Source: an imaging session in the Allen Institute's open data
# Inhibitory cells in mouse visual cortex keep track of where the stripes are

Swap the black and white bars of a striped pattern and its orientation, contrast and average brightness all stay the same. A neuron that averages over many neighbours should hardly notice. Inhibitory neurons of the mouse visual cortex are often described as just such averagers.

In this mouse, 72% of those studied noticed. Several seconds after a motionless grating appeared, they differed as much between its two black-and-white versions as between vertical and horizontal stripes. They held this pattern for at least 20 seconds, doubled it when the mouse ran, and kept much of it after the mouse had lost interest in its task. The task left a separate mark. When the running mouse answered a change of grating, the shallower inhibitory cells dropped their activity for several seconds.

## The circuit and the experiment

Inhibitory neurons in primary visual cortex come in several families. Parvalbumin cells inhibit the cell bodies of excitatory neurons, somatostatin cells inhibit their dendrites, and VIP cells mainly inhibit other inhibitory cells. Layer 1, just under the surface, has types of its own. Here all families carried the calcium indicator jGCaMP8s, so depth and behaviour are the only clues to a cell's identity.

Eight planes, from 24 to 310 µm deep, were imaged about 11 times a second for an hour in a four-month-old male. The tissue drifted, carrying cells near the edges out of view, so this account rests on 301 cell bodies from the interior. None appeared to be the same cell seen in two planes. Activity is given in SD, the standard deviation of each cell's own signal over the hour. The calcium signal follows firing but outlasts it.

The mouse stood on a running disc and was at an early stage of learning to detect visual changes. A grating stayed on the screen, with no blank intervals, until it switched between vertical and horizontal. Licking within a second earned water, and licking too early postponed the change. There were 318 changes, typically 9 seconds apart. Each orientation came in two versions, A and B, a half-turn apart. Only the angles were recorded, and the usual convention is assumed for which is vertical. In the published protocol the gratings are static, with a black–white border at the centre of the screen (Groblewski et al., 2020), so a half-turn should swap black and white. The version made no difference to reward.

In the first 28 minutes the mouse answered 108 of 126 changes and licked at 2 of 14 sham changes, although it cut short over half of all trials by licking early. Its typical reaction took half a second. It then faltered, and between minutes 40 and 58 it answered none of 104. It answered three more just before the end.

## Most cells distinguish a grating from its negative

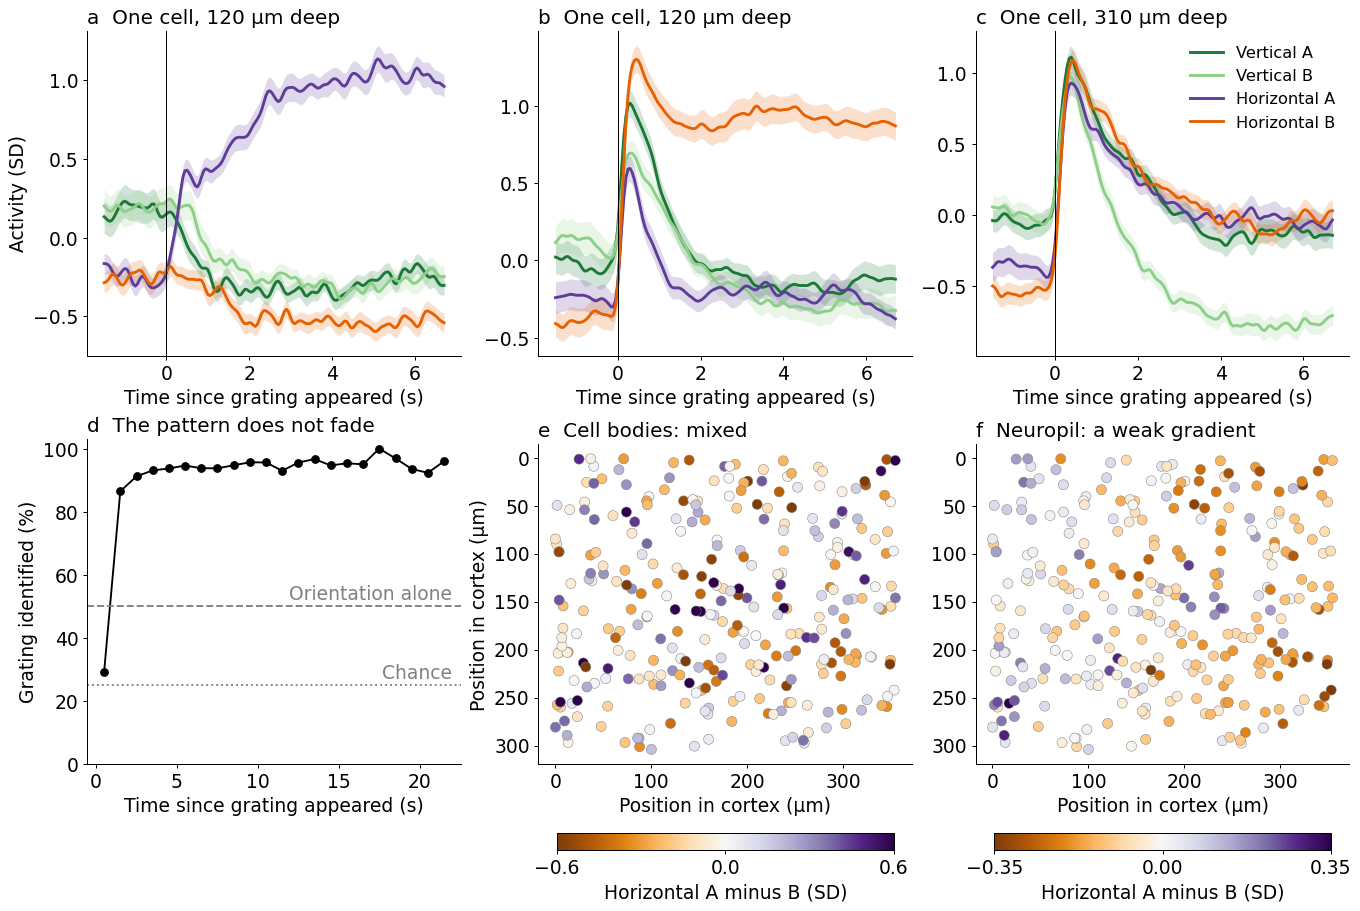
Panels a to c show three especially clear cells. The first climbed steadily under one horizontal grating and fell under its negative. The second, at the same depth, preferred the opposite version. The third greeted all four gratings with a similar brief response and then sank under just one of them.

Between about 4 and 7 seconds after a change, 217 of the 301 cells distinguished A from B for at least one orientation: 171 for horizontal stripes and 123 for vertical. These counts allow for running, licking and slow drift. Shuffling the versions typically left no such cells. Selective cells were common at every depth, making up 62% of the layer 1 plane and 79% of the three deepest planes.

The typical (root-mean-square) difference per cell was 0.33 SD between the horizontal versions and 0.22 SD between the vertical ones. Between one vertical and one horizontal grating it was 0.29 SD. The position of the bars therefore mattered about as much as their tilt. Orientation did add a bias, with 126 cells more active under horizontal stripes and 41 under vertical.

Most cells contributed modestly, and a tenth of them carried nearly half of the squared difference between versions. Even so, the information was widely shared. The population identified which of the four gratings was on the screen in 94% of held-out presentations, against 25% by chance and 50% from orientation alone. Without its 30 most selective cells it still scored 92%.

Stray light from the screen is an unlikely cause, because cells in the same plane moved in opposite directions and took seconds to do so. The glow of surrounding fibres, the neuropil, does not explain it either. With that glow subtracted in full, 213 cells remained selective.

Other work suggests a mechanism. Parvalbumin cells are broadly tuned, but they differ from one another, and they are most strongly connected with excitatory cells that share their preferences (Znamenskiy et al., 2024). Many excitatory cells have separate light-preferring and dark-preferring zones in their receptive fields. An inhibitory cell that weights a few of them heavily would inherit a preference for where the bars fall. Simple sensitivity to the brightness of one patch of screen would also suffice, and four gratings cannot separate these accounts.

## The pattern lasts as long as the grating

Visual responses usually adapt to an unchanging image, and in the resting mouse the average response lost about three-fifths of its peak within 2 seconds. The differences between cells persisted (panel d above). The pattern seen at 4 to 7 seconds still identified the grating in 69 of 71 presentations at 10 to 12 seconds, and in 24 of 25 at 20 to 22 seconds. In the 56 presentations lasting more than 15 seconds, the A-versus-B signal measured 0.26 SD at around 5 seconds and 0.25 SD at around 13 seconds.

Selectivity was present from the start, though detectable in fewer cells. Some sixty cells separated the versions in the first half-second, compared with 193 in a half-second taken 5 seconds later. Much of this growth is probably calcium accumulating, since the firing inferred from the signal was at least as selective at the start.

The cells kept no lasting memory of the image. When the grating changed, the old pattern halved in under a second and was gone by 4 seconds, without reversing into an afterimage. This points to continuous drive from the eye. Small eye movements might keep that drive fresh, but locomotion was not required: the cells identified the grating in 82 of 94 presentations during which the disc stayed essentially still.

## Neighbours disagree, over a faint map

Nearby points in visual cortex look at nearby points on the screen, so neighbouring cells might be expected to prefer the same version. They hardly did (panel e above). Selective cells within 50 µm of each other across the cortical surface agreed in 51% of pairs for horizontal stripes and 57% for vertical, where chance is about 50%. A smooth gradient across the field explained about 1% of the variation among cells.

The neuropil, which here consists of inhibitory axons and dendrites, showed a weak gradient (panel f). It explained 25% of the variation in preference for the horizontal versions and 8% for the vertical versions. Neuropil blends many fibres and looks about this smooth even with the versions shuffled, but both gradients were steeper than shuffles produced. They crossed at a right angle, give or take 30 degrees, as expected if crossed stripes are laid onto a map of visual space. The horizontal gradient pointed the same way in seven of the eight planes. The vertical one did so in only five, and it vanished in the second half of the hour.

A plausible reading is that pooled inhibition carries a blurred image of the bars, while each cell's own inputs scatter its preference widely around that image. Receptive fields were not mapped, so this remains a guess.

## Each change sets off a burst, strongest in the deeper cells

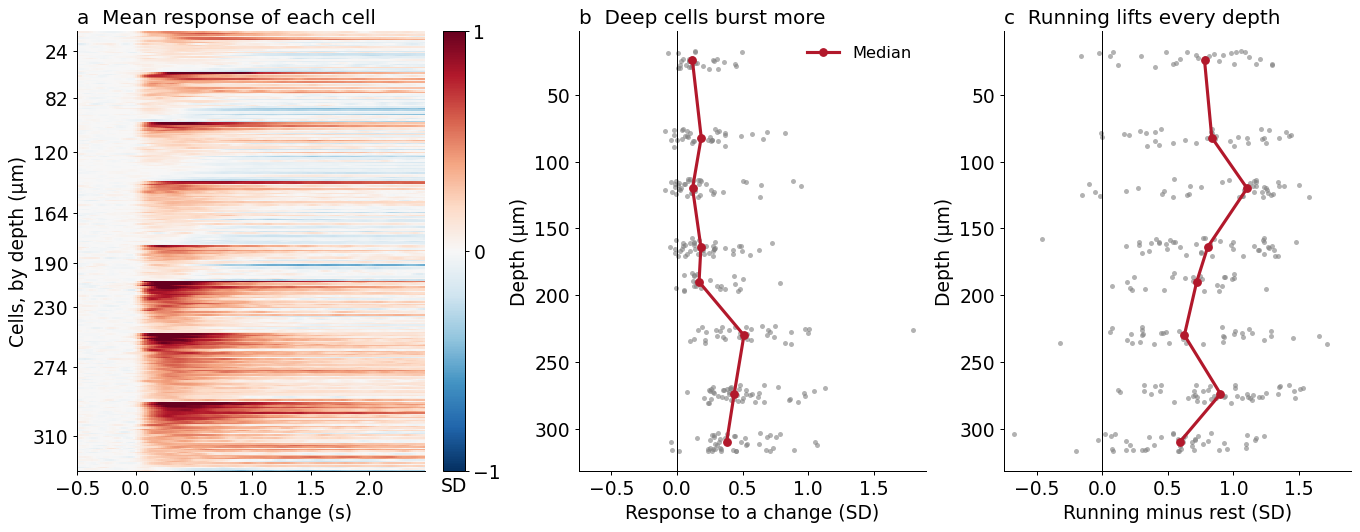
On top of the held pattern, a change produced a brief surge of population activity, here called the burst. In the first half-second 265 cells rose and 5 fell. With the neuropil subtracted in full, a severe test, 212 rose and 32 fell. Sham changes drove no cell reliably, and the burst persisted on 32 changes at which the mouse neither answered nor moved the disc.

Its size stepped up between 190 and 230 µm (panels a and b). The median response was 0.12 SD in layer 1, 0.16 SD at 82 to 190 µm, and 0.44 SD at 230 to 310 µm. The step survived neuropil subtraction. The deeper cells lie nearer the main input from the thalamus and probably include more parvalbumin cells. Either could explain their stronger response.

They did not lead in time, however. Among 207 clearly responding cells, the median cell reached half its peak about 90 ms after the change, and four-fifths did so between 40 and 150 ms. Each cell tended to keep its place in this order across separate halves of the trials (rank correlation 0.74). Yet the medians of all eight planes lay between 70 and 110 ms, with the deep cells, if anything, slightly later. Early and late cells were mingled through the imaged depth. Differences finer than the 93 ms between images emerge only as averages over many changes, and the absolute times may be off by tens of milliseconds.

The burst was dependable in the population, which rose on 316 of the 318 changes, but small in most single cells. On a typical change only 20% of cells rose clearly above their ordinary fluctuations, where 5% would by chance. That need not mean the rest were silent, because about the same share would stand out if every cell gave its average response every time. Only 21 cells stood out on more than half of the changes, and 17 of these were deep.

Over the hour as a whole, the large events of inhibitory cells were slow swells. In the 143 cleanest cells, rises of more than about 1.5 SD came about twice a minute and lasted about 3 seconds at half height, so they probably reflect long trains of spikes.

## Running lifts nearly every cell

The mouse ran for 24% of the hour, and running moved these cells more than a change of grating did (panel c above). It raised 277 cells and lowered 5, or 238 and 26 with the neuropil subtracted in full. The median lift was 0.78 SD, compared with 0.28 SD for the burst, and it showed no comparable step with depth.

The cells cared more about whether the mouse moved than how fast. Shuffling along at 2 to 4 cm/s already brought about 60% of the rise seen above 15 cm/s. After the mouse stopped, the population took 2 seconds to fall halfway back.

This agrees with earlier work showing that running raises VIP, somatostatin and parvalbumin cells alike while a visual stimulus is present (Pakan et al., 2016). The saturation at low speed suggests a switch of brain state, probably involving acetylcholine and noradrenaline. Without a measure of the pupil, movement and arousal cannot be separated here.

## Running doubles the held pattern but hardly enlarges the burst

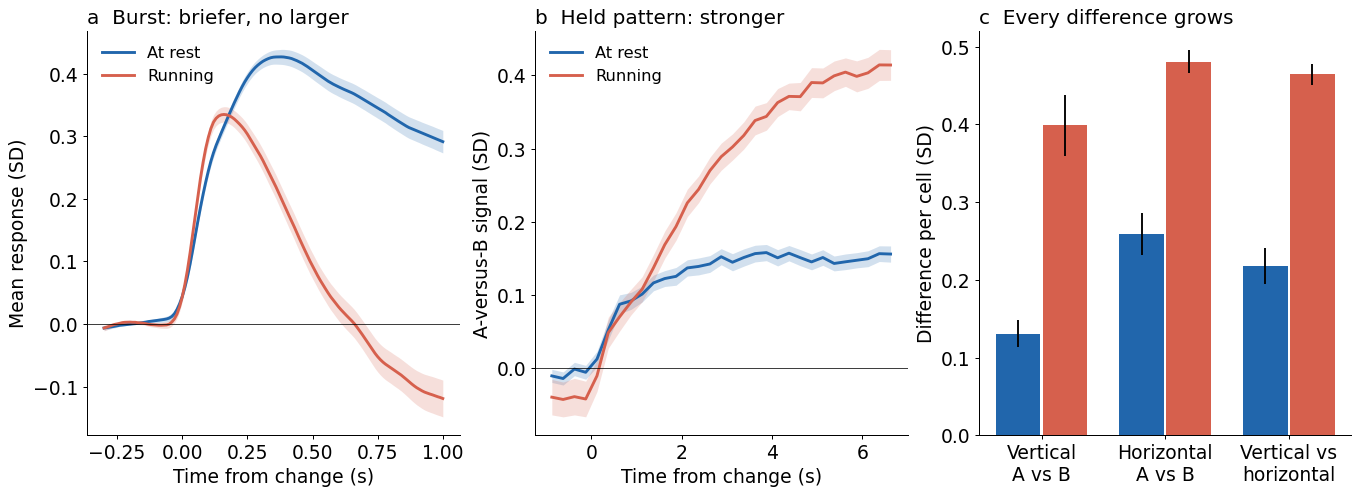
If running simply turned up the gain of these cells, both kinds of visual response should grow. Overall, the burst did not (panel a). Over its first 0.3 seconds it averaged 0.32 SD during running and 0.33 SD at rest. Running enlarged it in 37 cells and shrank it in another 37. It did become briefer, peaking at 0.16 seconds instead of 0.38, and at a somewhat lower height. Some of that belongs to the dip described in the next section. On ten changes after the mouse had stopped answering, running made the burst about a quarter larger.

The held pattern, in contrast, kept building for longer during running (panel b) and ended up twice as large (panel c). The typical difference between A and B rose from 0.21 to 0.44 SD, a little over twofold, with an uncertainty range of 1.7 to 2.7. It grew in 186 of the 217 selective cells. The difference between orientations doubled too. The factor was 1.8 within the first 40 minutes alone, so the mouse's late idleness does not account for it. It was 1.9 in the 41 cells whose overall level running lifted little or not at all, which argues against a mere effect of brighter indicator.

One explanation is that a sudden change drives the circuit strongly in any state, whereas the weak input from a static image needs the extra excitability of running to pass threshold. Another lies in the eyes. Head-fixed mice make mostly horizontal saccades (Zahler et al., 2021), which would refresh vertical edges more than horizontal ones. Running did boost the vertical difference more, about threefold against 1.9-fold. But that gap was less clear early in the session, and sideways eye movements would not readily explain the boost for horizontal stripes. Both mechanisms may contribute.

## Shallower cells dip when the running mouse answers

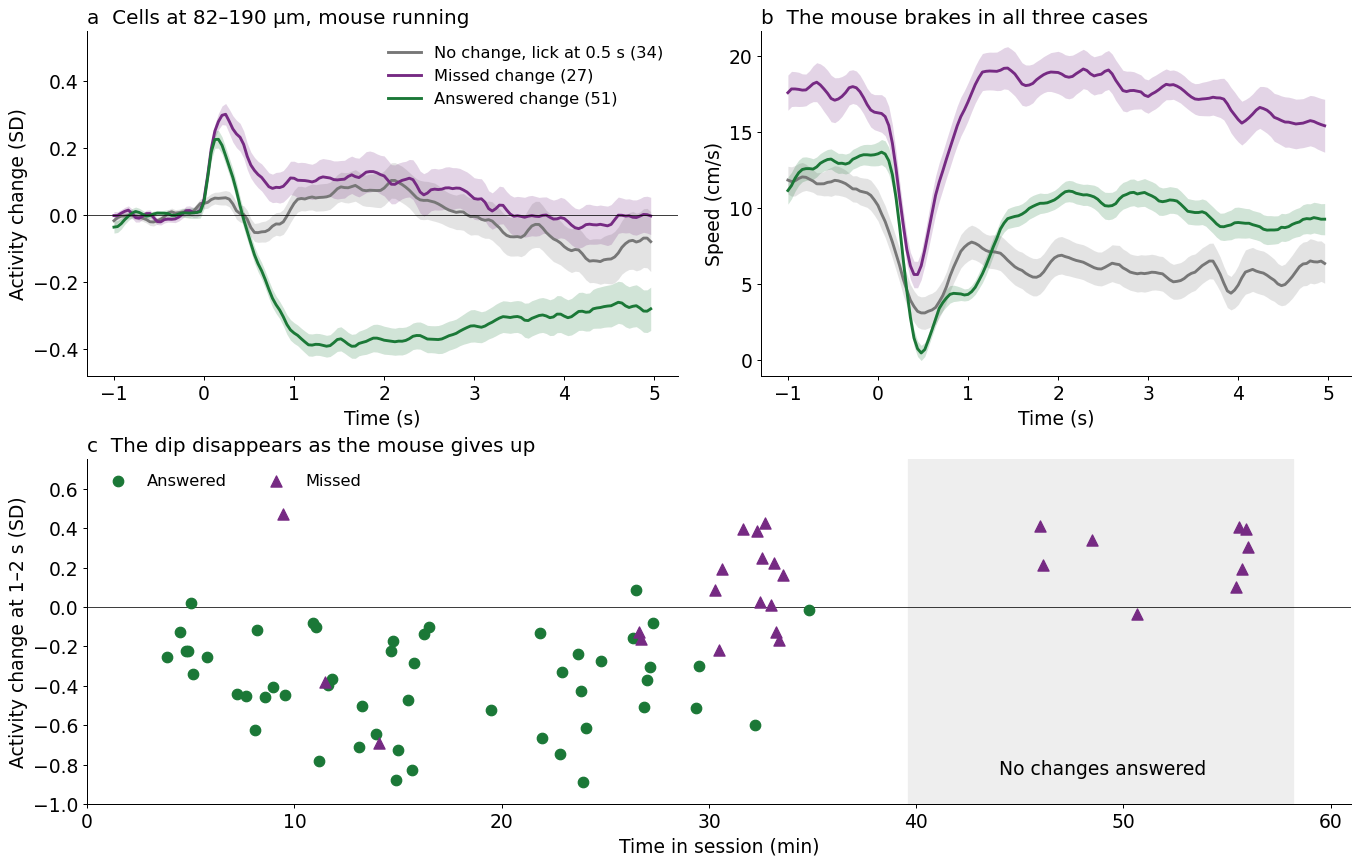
When the mouse was running and answered a change, the burst gave way to a long trough (panel a). Of the 142 cells at 82 to 190 µm, 104 fell below their previous level and 6 rose. The group lost 0.38 SD at 1 to 2 seconds, nearly half of what running had given it, and was still low at 6 seconds. Its activity fell on 49 of 51 such trials. Deeper cells lost only 0.16 SD. The cells that running lifted most dropped furthest (rank correlation 0.57), and the resting mouse showed no such dip.

The obvious explanation is that the mouse stopped to drink, and it did brake almost to a halt (panel b). But on 34 occasions it slowed nearly as much to lick when nothing had changed, and the cells rose slightly, by 0.07 SD. On 21 answered trials it was back near its former speed within 1 to 2 seconds, and the dip was just as deep. The image change alone was not enough either, since missed changes left the cells 0.11 SD higher. Licking may contribute, however. The mouse licked about six times for water and only twice otherwise, and its few unrewarded bouts of three or more licks brought a shallow dip of about 0.1 SD.

The fall could start before the water. Activity passed through its baseline at about 0.43 seconds whether the rewarded lick came early, at 0.46 seconds on average, or late, at 0.72. But that was also the moment of hardest braking, and unrewarded licks brought a brief sag at about the same time, so drinking could still be what deepens and prolongs the trough. Four of the five changes missed while running in the first 28 minutes were followed by some dip without any water, whereas the 22 later misses were followed on average by a rise (panel c). This hints at a role for engagement in the task, but five trials are too few to establish it.

My guess is that these cells, many of which may be VIP cells given their depth and response to running, receive an extra drive while the mouse waits for a change, and lose it once the mouse answers. Alternatively, answering or drinking may recruit other cells that inhibit them. The sign is unexpected, because reward activates most VIP cells across the cortex in mice learning an auditory task (Szadai et al., 2022). A minority responding in that way could be hidden in this mixed population.

## The cells go on seeing after the mouse stops answering

The mouse's 18 minutes without an answer were not a failure of this circuit to register the gratings. The population rose after every one of the 104 ignored changes. With the mouse at rest, the burst over the first half-second averaged 0.38 SD for those changes and 0.34 SD for answered ones. In the 132 cells whose brightness was most stable, ignored changes gave the larger burst, 0.39 against 0.28 SD.

The held pattern survived with some loss. At rest it identified the grating 87% of the time during this period, compared with 96% earlier. It had also shifted, since the pattern from the first 28 minutes alone identified only about 70% of these late gratings. The difference between the horizontal versions barely changed in size, while that between the vertical versions halved. Drift of up to 14 µm in depth may have contributed, and it makes early-versus-late comparisons of single cells untrustworthy.

The mouse's legs also showed that it saw changes it did not answer. It cut its speed by more than half after 20 of the 27 changes it missed while running, something it did at only 19% of comparable random moments. Having earned over a millilitre of water, it had most likely lost its thirst. Ten further changes in the idle period came with a free drop, and it ignored seven of those drops.

In this one mouse, then, the inhibitory population carried a detailed and lasting report of the image, strengthened by running and still present when the mouse stopped using it. Inhibition that differs between a grating and its negative could restrain the particular excitatory cells that each image drives. Testing that would take a recording of those excitatory cells, and knowing which families supply the pattern would take molecular identification of the inhibitory ones.

